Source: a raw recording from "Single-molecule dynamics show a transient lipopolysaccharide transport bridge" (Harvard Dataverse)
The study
The authors image single dye-labelled subunits (LptA, B, C, D or E) of the machine that carries lipopolysaccharide from the inner to the outer membrane of bacteria (inferred to be live Escherichia coli). Some recordings are for tracking, others for spot lifetimes; some use arabinose-induced LptC variants or LpxC inhibition, with controls.

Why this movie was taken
It is one of many 0.1 s-per-frame tracking recordings of single subunits in untreated cells. Yellow to white is labelled LptB, the cytoplasmic ATPase of the inner-membrane complex (tag and dye unknown). TIRF lights only the cell side next to the coverslip. Blue is cell bodies from one inverted phase-contrast still taken about 43 s earlier and repeated in every frame, so it cannot show change and may be offset. No stimulus is recorded. 150 frames, 0 to 15.2 s, are the start of a 51 s recording; spot-rich 30.7 µm crop, 0.080 µm per pixel, lightly smoothed, static background subtracted, fixed contrast, no bleach or drift correction. Spots can vanish by bleaching, blinking or leaving the lit zone; some may be dye on the glass.

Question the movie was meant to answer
Where do labelled LptB spots appear relative to the cells, and how does each behave over time, in position and in brightness?

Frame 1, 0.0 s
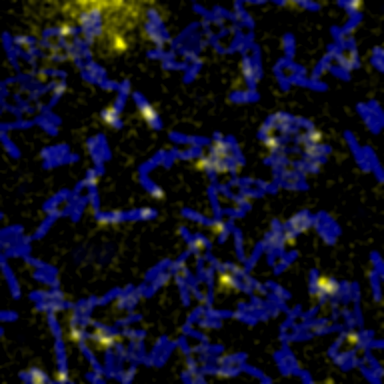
These are probably live *E. coli*, rods lying singly and in crowded clumps on glass. From other work, each cell must move lipopolysaccharide made at its inner membrane across the periplasm to its outer surface. Two LptB ATPases sit on the cytoplasmic face of LptF and LptG; their ATP hydrolysis extracts lipopolysaccharide and pushes it through LptC, an LptA bridge, and LptD/E in the outer membrane. LptB therefore reports on the bridge only indirectly: in a bridged complex it should be held nearly still, whereas in an unbridged one it should drift within the inner membrane. LptB free in the cytoplasm would move too fast to form a sharp spot at 0.1 s. Tracking is meant to separate these states.

At this moment labelled LptB is sparse: one or two compact spots mark some rods, along the flank or near an end, while many cells show none. That fits low labelling density and says little about total LptB. Brighter spots may hold several dyes, possibly both LptBs of one complex. Fainter haze over the clumps could be moving or out-of-focus LptB, or autofluorescence. The broad glow with a bright spot beside cells is probably debris or dye on glass. Mobility cannot yet be judged.

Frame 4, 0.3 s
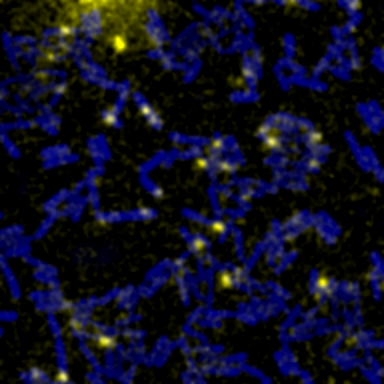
LptB already appears to behave in two ways. In one isolated rod, a single elongated signal resolves within 0.2 s into two spots about 1 µm apart along the cell, so the rod probably carries at least two labelled LptBs in separate complexes. Once resolved, the spot nearer mid-cell stays put to within about 0.1 µm, while the other lies a few tenths of a micrometre further toward the lower end. Movement of that second spot would suit LptB drifting with LptF/G in the inner membrane, unattached to an outer-membrane partner. One dye blinking off as another lights up nearby could look similar.

The adjoining rod keeps its LptB near one end, and a neighbouring cell holds a fainter spot at its tip. These could be bridged complexes, but four frames are too few to tell, and movement confined at a curved pole would also look small.

In the lower clumps, one spot has largely gone by 0.3 s and another faded within the first 0.1 s. Bleaching, blinking or movement out of the lit zone could explain these losses; they do not show complex disassembly.

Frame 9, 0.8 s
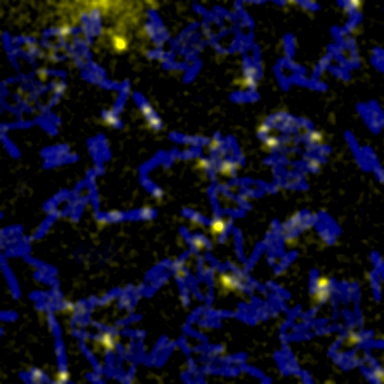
Several LptB molecules stay held in place, while others nearby probably move. In the ring-shaped clump, at least three spots keep their positions for the full 0.5 s, as does the bright spot where several rods meet. The adjoining rod's LptB also remains near its end. Free two-dimensional drift in the membrane should have shifted these spots visibly, so they are candidates for LptB in bridged complexes, although dye stuck to the glass or confinement at a pole would also look still.

Beside one steady spot in the lower central clump, a fainter companion is sharp at 0.4 s, blurs, then reappears about 0.7 µm away by 0.7 s. This suggests a mobile LptB complex, probably unbridged, passing within 1–2 µm of an anchored one, but crowding leaves the link between frames uncertain.

The isolated rod still carries two spots about 1 µm apart, which strengthens the case for separate complexes there. The one near mid-cell keeps its position while the lower one shifts by 0.2–0.5 µm between frames, so only the lower one need be drifting. The spot where the rods meet dims at 0.5 s and recovers in place, so brightness alone cannot report LptB number or loss.

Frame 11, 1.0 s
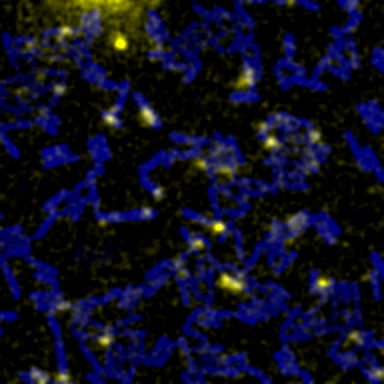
In the isolated rod, one LptB stays near mid-cell while the other moves to it. The two spots, about 1 µm apart at 0.8 s, blur and by 1.0 s form one elongated signal at the mid-cell site, which itself shifts little. The lower complex would have travelled roughly 0.8 µm in 0.2 s, fast but conceivable for LptB carried by unbridged LptF/G in the inner membrane; the other could be bridged. Overlap below the resolution limit does not mean the complexes bind, and blinking of two dyes along the rod could look similar.

In the lower central clump, the companion LptB brightens beside the steadier spot and joins it in a short bar, again suggesting movement around a held complex. Beside the square block of cells, a bright LptB stays in place while its fainter neighbour fades within 0.2 s, by motion, blinking or bleaching.

In the ring-shaped clump, one of the held LptB spots fades at 0.9 s and stays weak, whereas another persists in place, so it remains the stronger candidate for a bridged complex.

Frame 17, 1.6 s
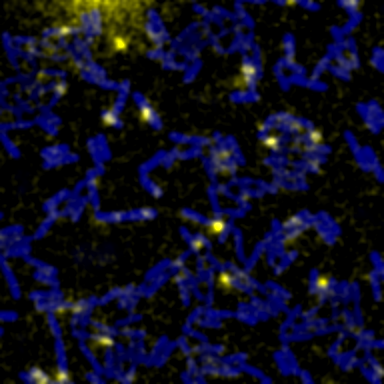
LptB in the isolated rod redistributes around a fixed site, whereas LptB elsewhere stays held. The rod's signal contracts to a weak spot near mid-cell by 1.2 s, stretches along the cell axis by 1.5 s, then sharpens into one bright spot at 1.6 s. The mid-cell end of this signal keeps its position throughout, and the spot is brightest when the two ends coincide. That fits one held LptB complex and one drifting in the inner membrane, probably unbridged, which smears within a 0.1 s exposure and passes back over its neighbour; blinking of the second dye could contribute.

By contrast, LptB where the rods meet and beside the square block barely shifts over 0.6 s, extending the case for bridged complexes, or for dye on glass. In the ring-shaped clump, the strongest held LptB dims at 1.5 s and recovers in place.

At the edge of the central clump, a stationary LptB persists to 1.3 s, then is gone from 1.4 s onward; this abrupt loss in place suggests bleaching or blinking more than drift. In the lower central clump, the companion LptB drops out after 1.4 s, leaving the steadier one alone.

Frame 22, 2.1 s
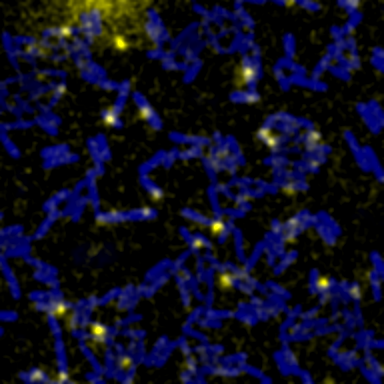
LptB complexes probably switch between drifting and staying put here. Where cells join in the lower-left clump, diffuse LptB signal at 1.6 s gives way by 1.8 s to one sharp spot, which shifts only a few tenths of a micrometre through 2.1 s. A drifting complex may have been captured by an outer-membrane partner, though a dye blinking on in an already held complex would look the same.

Nearby, LptB stays within a small area until 1.9 s, shows a double or stretched signal at 2.0 s, then sharpens about 0.9 µm away by 2.1 s. Such a jump in 0.1–0.2 s would be fast for an LptB–LptF/G complex in the inner membrane, so two neighbouring molecules exchanging brightness is a serious alternative.

The isolated rod's signal smears toward the lower end from 1.7 to 1.9 s, then gathers again at the unmoved mid-cell spot, supporting continued drift of one complex past a held one. LptB where the rods meet and beside the square block remains fixed, while a second spot strengthens beside the held one in the ring-shaped clump.

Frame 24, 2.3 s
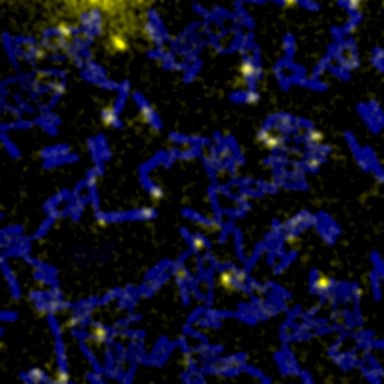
Several LptB spots that had been held in place go dark, which limits how long each complex can be followed but does not show that bridges came apart. Where the rods meet, LptB steady since early in the movie weakens at 2.2 s and is gone by 2.3 s without visible displacement. That suits bleaching or blinking better than release and drift, and it dimmed and recovered once before.

At the cell junction in the lower-left clump, the LptB that sharpened by 1.8 s broadens and shifts slightly at 2.2 s, leaving only diffuse haze at 2.3 s. This looks more like resumed motion, so any capture was probably brief, although bleaching could also have removed it. The bright LptB nearby drops sharply in brightness almost in place, perhaps because one of several dyes was lost.

LptB beside the square block stays fixed and bright, still a candidate for a bridged complex or dye on glass. In the lower central clump, the held LptB persists while a faint companion reappears beside it.

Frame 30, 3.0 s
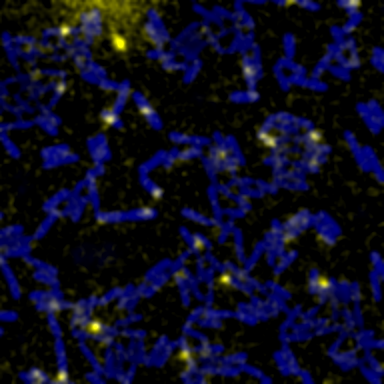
LptB in the lower-left clump again alternates between shifting and staying put. Its weakened spot brightens at 2.6 s beside a blurred companion, moves about 0.4 µm by 2.7 s, then holds nearly still to 3.0 s. This could be an inner-membrane complex drifting briefly before capture by a bridge, but neighbouring dyes blinking could also displace the spot's centre. The recovery argues against my earlier suggestion that one of several dyes was lost; blinking, motion blur or movement out of the lit zone fits better.

In the upper rod just above a short horizontal cell, LptB stretches along the rod by 2.6 s and fades at 2.7 s. Smearing before the loss favours drift, though bleaching may have followed.

LptB beside the square block, in the ring-shaped clump and in the lower central clump stays in place, the last now without its companion. In other cells about 7 µm below, another LptB appears at 2.9 s and strengthens by 3.0 s, through blinking on or slowing down.

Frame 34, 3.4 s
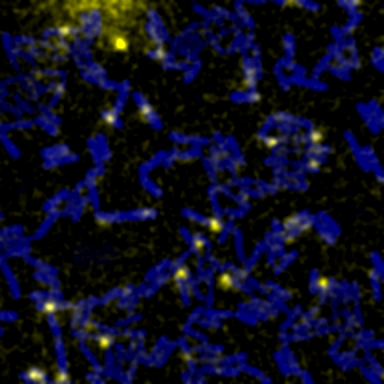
Two separate LptB complexes, rather than one that moves, explain the change in the lower-left clump. A second LptB appears about 1.5 µm from the bright one at 3.1 s, both are sharp at 3.3 s, and only the newcomer remains strong at 3.4 s. The newcomer lies, within about 0.1 µm, where LptB had sat until 1.9 s. This strengthens the neighbour-exchange explanation for the fast apparent jump near 2.1 s, with a held complex going dark and recovering. The other LptB creeps perhaps 0.3 µm before dimming, compatible with slow drift followed by bleaching, blinking or faster movement.

Where the rods meet, LptB returns at 3.1 s within about 0.1 µm of the spot lost at 2.3 s, then strengthens and shifts 0.3–0.4 µm by 3.4 s. Recovery of a dark dye in the same complex is the simplest reading, so that loss was not permanent bleaching; arrival of another complex at the same anchor is possible. In the central clump, another LptB brightens, fades and returns at one site, favouring blinking of a held complex. LptB at the bent chain's tip fades in place by 3.4 s, probably by bleaching or blinking. LptB beside the square block stays fixed.

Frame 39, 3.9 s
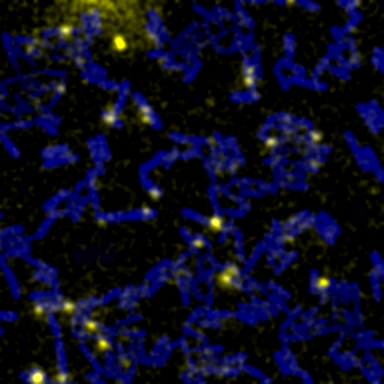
LptB in the lower-left clump moves between sites too quickly to be followed with confidence. The spot at the cell junction weakens from 3.4 to 3.6 s, another is sharp about 1.4 µm away by 3.7 s, and by 3.9 s two sit some 2.4 µm apart. At least two labelled complexes are therefore present, either drifting in the membrane or alternately blinking on. The nearby pair now persists together, confirming two separate complexes there.

In the lower central clump, the companion LptB returns at 3.6 s, brightens, and shifts closer to the held spot by 3.9 s. This again looks like an unbridged complex with limited mobility beside a possibly bridged one.

In the central clump, LptB drops abruptly at 3.5 s, leaving a faint remnant in place, which favours blinking or bleaching over drift. LptB also reappears at the bent chain's tip from 3.7 s, so its earlier loss was more likely blinking than bleaching, unless another molecule arrived. LptB beside the square block remains fixed.

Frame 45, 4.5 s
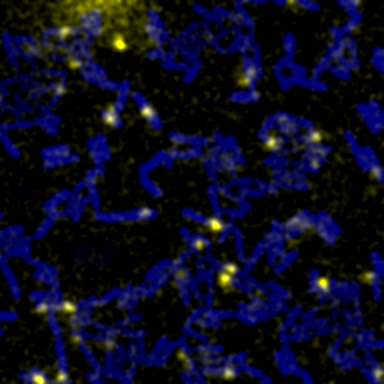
LptB at the lower-left cell junction now stays put throughout, while its neighbour about 2.4 µm away vanishes by 4.1 s and returns near the same place at 4.5 s. That favours separate complexes, one blinking or leaving focus, over travel between sites as I allowed earlier. In the adjacent pair, one LptB is lost between 4.0 and 4.1 s. The other moves only slightly and fades to haze by 4.5 s; these independent losses could be bleaching, blinking or renewed fast movement.

In the lower central clump, the companion LptB resolves from the steady spot at 4.0 s and stays within about 1 µm, dimming at times. It now looks more confined than freely drifting.

The isolated rod's signal is weak and a little blurred near 4.2 s, then from 4.3 to 4.5 s is one compact spot, about half as bright again, at the mid-cell site that LptB has occupied throughout. The drifting complex has probably come to lie over the held one; capture beside it is possible, but overlap does not show it. LptB at the bent chain's tip fades again. LptB in the ring-shaped clump and beside the square block remains fixed.

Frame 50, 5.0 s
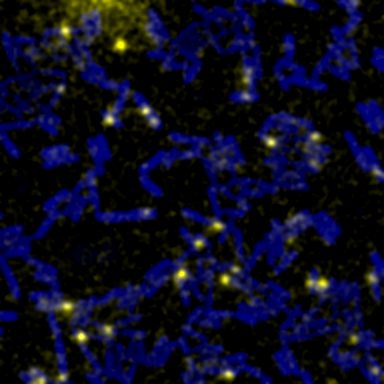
LptB in the isolated rod goes on drifting past a held neighbour, and this rod still holds two labelled complexes. Its compact signal stretches along the cell axis from 4.7 s, extends toward the lower end, then resolves by 5.0 s into two spots about 1.1 µm apart. The upper of these lies exactly where LptB has stayed since early in the movie. The earlier merging was therefore probably a mobile, unbridged complex overlapping a held one, although blinking could still contribute.

In the central clump, a faint LptB holds its position until 4.9 s, then brightens sharply within 0.1 s without moving. That favours a dark dye recovering in a held complex over arrival by drift. In the lower-left clump, two LptB spots about 2 µm apart emerge from haze at 4.9 s and sharpen by 5.0 s, either slowing, perhaps by capture, or blinking on.

LptB beside the square block stays fixed, but a second spot appears about 1 µm away at 5.0 s. The bright LptB at the lower-left edge weakens from 4.8 s and leaves only haze, by bleaching, blinking or moving off.

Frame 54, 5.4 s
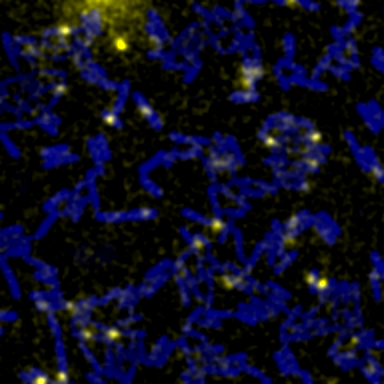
One LptB in the isolated rod again explores the lower half of the cell while the other stays near mid-cell: the two spots draw together at 5.1 s, form one bright spot between their positions at 5.2 s, then leave only the mid-cell spot, dimmer, by 5.4 s. This fits an unbridged complex drifting over a held one, then blinking, bleaching or moving off.

In the lower central clump, the LptB held in place since the start drops abruptly at 5.1 s and leaves only faint, shifting signal nearby. Loss without travel favours bleaching or blinking, while its companion wanders about 0.7 µm and fades. In the central clump, the LptB that had brightened abruptly fades over 0.4 s almost in place, suggesting a brief bright period of a held complex.

Beside the square block, the newer LptB vanishes by 5.2 s and returns by 5.3 s about 0.4 µm away while its steady neighbour stays. Blinking with some local movement is likelier than a firmly held complex. The lower-left clump's pair fades and recovers unevenly, each spot finally displaced about 0.5 µm, which suits local drift plus blinking and weakens the idea that both had just been captured by bridges.

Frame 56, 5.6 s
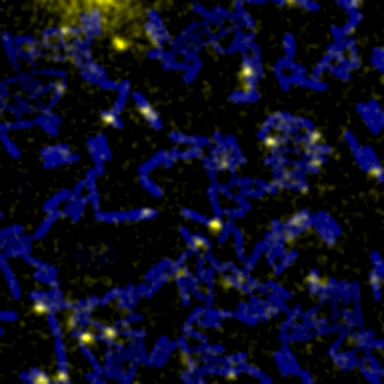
LptB in the upper rod just above the short horizontal cell goes from a spread-out signal at 5.4 s to a sharp spot by 5.5 s, which stays put at 5.6 s with a weaker signal about 1.3 µm away along the rod. A drifting inner-membrane complex may have slowed, perhaps through capture by a bridge, but two frames cannot exclude a dye blinking on.

Beside the square block, the brighter LptB of the pair drops abruptly at 5.6 s to a faint remnant in place while its neighbour stays. Loss without displacement favours bleaching or blinking over bridge disassembly.

At the left edge of the lower-left clump, LptB sharpens at 5.5 s and stays put. The nearby pair remains about 2 µm apart, shifting only about 0.3 µm, so these complexes look more confined than over the previous interval. In the isolated rod, the mid-cell LptB keeps its place while signal extends toward the lower end at 5.6 s, so the drifting complex is probably still present.

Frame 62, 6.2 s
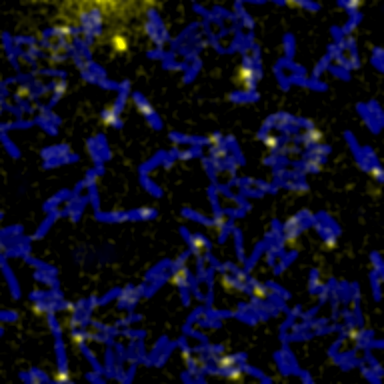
LptB complexes here show both drift and abrupt loss. In the lower-left clump, the pair stays about 2 µm apart to 5.8 s; one LptB then weakens and is gone by 6.0 s, while the other dims and edges about 0.5 µm away by 6.2 s. Such slow displacement is about what an unanchored inner-membrane complex would show. At the bottom of the same region, one LptB shifts by up to 0.5 µm from 5.8 to 6.0 s and vanishes in a single frame at 6.1 s, its steady neighbour unaffected, through bleaching, blinking or faster movement.

Where a short rod abuts its neighbours, LptB dims at 5.7 s, recovers nearly in place, elongates by 6.0 s and then fades. Blinking of a held complex is likely, perhaps with a second dye beside it.

In the upper rod, LptB blurs at 5.9 s but returns close by, which favours confinement, possibly by a bridge. The ring-shaped clump and the rod just below where the rods meet keep LptB fixed, whereas the lower central clump shows only brief, weak flickers near its former held site. At the left edge of the lower-left clump, LptB dims from 5.7 s but stays within about 0.2 µm, so it still looks held while its dye flickers.

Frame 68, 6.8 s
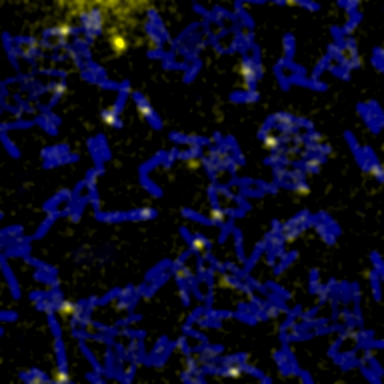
LptB behaves mostly as held complexes here, with losses that come without travel. In the lower central cells, one LptB keeps its position and is bright at 6.5 s, then is gone by 6.6 s. Bleaching or blinking explains this more simply than bridge release, which should leave a drifting signal. At the bent chain's tip, no LptB is detectable in this interval, so its dye is dark or the complex has left.

In the ring-shaped clump, the strongest LptB stays put while its counterpart on the opposite side fades from 6.7 s. Where rods join below the central clump, weak LptB sharpens by 6.4 s and stays to 6.8 s, about 0.9 µm from where LptB lay before; the same complex may have moved and been captured, or a different dye has recovered.

The isolated rod's LptB holds the mid-cell site it has kept from the start, with only a brief second signal toward the lower end at 6.7 s. The drifting complex is thus mostly out of view, and nothing indicates that it slowed. A spot appearing from 6.5 s just outside the central clump could be dye on glass, or LptB in a cell whose outline is offset.

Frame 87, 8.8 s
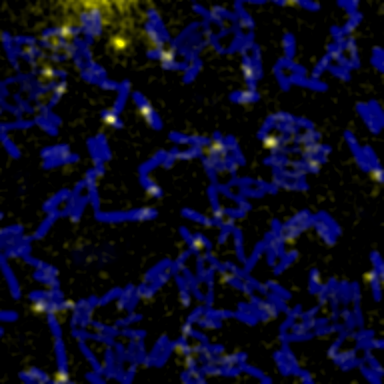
LptB in the isolated rod stays at its mid-cell site, where one labelled complex has remained all along; what has changed is that the second, drifting signal is no longer resolved. Loss of the mobile LptB from view, by bleaching, long blinking or movement off the lit side, explains this without any new capture by an outer-membrane partner. The adjoining rod's LptB and the ring-shaped clump's strongest spot also hold position.

LptB in the upper rod instead streaks along the cell from 7.1 s and is brightest about 1.4 µm away at its lower end at 7.4 s, then is weak by 7.8 s. A sharp spot is back near its first site at 8.1–8.6 s. This weakens my earlier reading of confinement there; drift or a second complex is likely.

At the bent chain's tip, LptB returns, brightens, disappears and returns, but now wanders over about half a micrometre and is centred about 0.3 µm from where it first sat. Local movement with blinking, or a different molecule, fits better than one dye blinking in a fixed complex. Where rods join below the central clump, LptB brightens, then fades without travelling. The spot just outside that clump is gone by 7.1 s.

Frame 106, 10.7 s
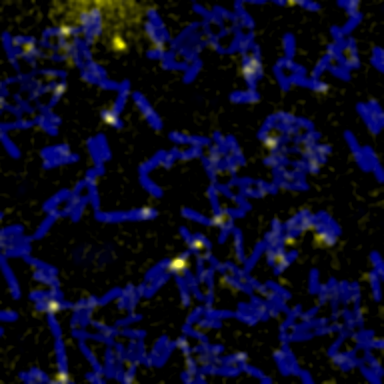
The isolated rod's held LptB goes dark after 9.2 s, and none is clearly visible there by 10.7 s. Loss without travel suits bleaching or long blinking, so how long that complex stayed anchored cannot be learned. The adjoining rod's LptB holds position.

Where rods join below the central clump, LptB is sharp from 9.7 to 10.0 s, shifts about 0.75 µm within 0.2 s, then stays put from 10.2 to 10.7 s. This is a pause, a quick move and another pause, as if an inner-membrane complex left one anchor and met another; two neighbouring dyes, one fading as the other lights, could look the same. On the rod just below, LptB stays fixed while a much brighter spot appears about 2 µm away between 10.4 and 10.7 s, from newly lit dye, several dyes together or arrival on the glass.

Farther down, another bright LptB appears by 9.1 s and fades almost in place by 10.4 s. At the lower-left cell junction, LptB disappears, then one spot holds still from 9.5 s, about 1.2 µm away: recapture or a different complex. The upper rod's LptB keeps spreading and regathering, consistent with drift.

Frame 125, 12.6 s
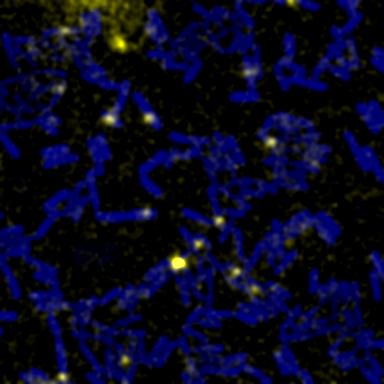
LptB is still present in the isolated rod, but away from the site that was held before: a compact spot appears near its lower end at 11.0 s, shifts a few tenths of a micrometre, is lost by 11.6 s, and one appears about 0.7 µm further up at 12.6 s. The old mid-cell site stays dark. A second, mobile LptB alternately pausing and moving too fast to resolve, or blinking, explains this, and bleaching remains a good explanation for loss of the held one.

Where rods join below the central clump, the LptB that had shifted brightens by 11.0 s and stays within about 0.15 µm to 12.6 s. The complex may have been captured by an outer-membrane partner. On the rod below, the very bright LptB fluctuates without travelling, as several dyes together, or dye on glass, would.

To its right, another LptB creeps about 0.7 µm from 11.3 to 12.6 s, suiting membrane drift; a separate spot appears 2 µm away by 12.6 s. In the arch-shaped clump, LptB spots fade by 11.6 s without clear travel, and the lower-left junction's LptB is also lost.

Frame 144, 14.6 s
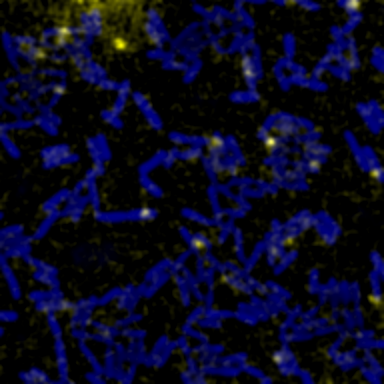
Several LptB signals that had been steady end here, so bleaching or blinking now limits how long complexes can be followed. The adjoining rod's LptB, held near one end for most of the movie, stays put and is lost after 13.5 s. The isolated rod's spot, which shifts up to about 0.5 µm between frames, is lost at about the same time. Where rods join below the central clump, LptB fades by 13.3 s with little travel, leaving its proposed capture untestable. No sharp spot leaves these sites. A weak spread signal persists in the adjoining rod, but it was already visible beside the held LptB before the loss, so it is not good evidence that a bridge broke and released a complex.

The very bright LptB signal fluctuates about twofold, remains strong at 14.0 s and is gone by 14.2 s. Independent dyes would usually bleach stepwise, so my several-dyes reading weakens, although display clipping could hide small steps; a particle leaving the glass fits better.

To its right, one LptB creeps about 1 µm toward its neighbour by 13.7 s, a speed expected of an unanchored inner-membrane complex; they then no longer resolve. In the central clump, LptB brightens to 14.3 s and dims nearly in place, favouring blinking of a held complex. The ring-shaped clump's strongest LptB remains fixed.

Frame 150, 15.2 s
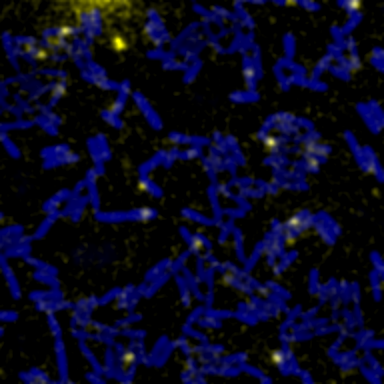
LptB still divides into held and mobile complexes as this excerpt ends. LptB near the end of the horizontal rod, on the rod just below where the rods meet and at the ring-shaped clump's strongest spot stays within a small area throughout, compatible with bridged complexes or, less interestingly, dye on glass.

In contrast, in the adjoining rod, whose held LptB was lost earlier, a weak LptB signal near the lower end at 15.0 s stretches along the cell at 15.1 s and lies about 1 µm further up by 15.2 s, as expected for an unbridged inner-membrane complex. It is close to the detection limit, and two blinking dyes could mimic it.

LptB sharpens at 15.1–15.2 s on the bent rod and in the arch-shaped clump, the latter out of diffuse signal; slowing, perhaps by capture, or dye recovery would fit. In the lower-left clump, LptB appears by 14.9 s, is lost, then returns about 0.5 µm away, suggesting local movement with blinking. LptB at the top of the central clump is gone from 14.9 s without travelling, so bridge release need not be invoked.

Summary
LptB is the cytoplasmic ATPase that powers lipopolysaccharide extraction through LptF/G. From other work, a complex bridged to LptD/E in the outer membrane should be nearly still, and an unbridged one should drift in the inner membrane. LptB showed both behaviours, even within one cell. LptB near the end of the horizontal rod, on the rod just below where the rods meet and at one site in the ring-shaped clump kept its position from 0 to 15.2 s, despite dimming at times. LptB in the lower central clump and beside the square block stayed put until abrupt loss at 5.1 and 5.6 s. In the isolated rod, one LptB stayed near mid-cell until it went dark after 9.2 s, while a second moved between it and the lower end from 0.1 to 5.4 s, overlapping it at times; mobile LptB reappeared there intermittently from 10.9 to 13.5 s. Other LptB moved 0.7–1 µm, either gradually or as a quick shift between pauses. Most held signals ended without travel, as the adjoining rod's did after 13.5 s, favouring bleaching or blinking over bridge disassembly.

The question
The movie answers this partly. Most sharp LptB spots overlie cells, on flanks, near ends or where rods join, though a few lie beside outlines that may be offset. Some keep their position throughout (compare 0.0, 6.8 and 15.2 s), scattering only 0.03–0.05 µm, whereas others redistribute within 0.1–0.5 s (isolated rod's second LptB, 0.1–1.0 and 4.7–5.4 s; upper rod, 7.1–7.4 s). Brightness fluctuates, drops abruptly or recovers in place (2.3–3.1, 4.9 and 5.6 s). Bridging itself is not shown: a bright off-cell spot beside the glow is equally still, so stillness alone is not proof. Crowding, blinking and bleaching also prevent a reliable account of switching or bridge lifetime.

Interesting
1. LptB moves at more than one speed. Creep of about 1 µm in 1.3 s (12.4–13.7 s) matches ordinary inner-membrane diffusion, such as 0.13 µm²/s for TatA (PMC4276291), so it need not be a hindered state. The upper rod's shift of 1.4 µm in about 0.3 s (7.1–7.4 s) is faster than expected even for a single-helix protein at 0.4 µm²/s (same source). LptB might be partly outside the full complex, or two dyes could exchange brightness. Confidence is low. Track isolated cells at shorter exposures, fit two- and three-state diffusion models, and compare LptA- or LptD-depleted cells.

2. LptB returns to one site after dark periods: where the rods meet (2.3–3.1 s) and in the lower-left clump (1.9–3.1 s) it came back within about 0.1 µm. Blinking is likeliest, but fresh LptB could be replacing another in the same LptF/G complex, or successive complexes could be captured there. The recurrence is fairly sure, its cause uncertain. Compare fixed cells and laser powers, then use two-colour LptB.

3. Some long-held LptB lies near rod ends. Outer-membrane partners might be concentrated or less mobile there, though curvature, focus and chance could explain it. Confidence is low. Map held LptB in many isolated cells against simultaneous outlines and labelled LptD.

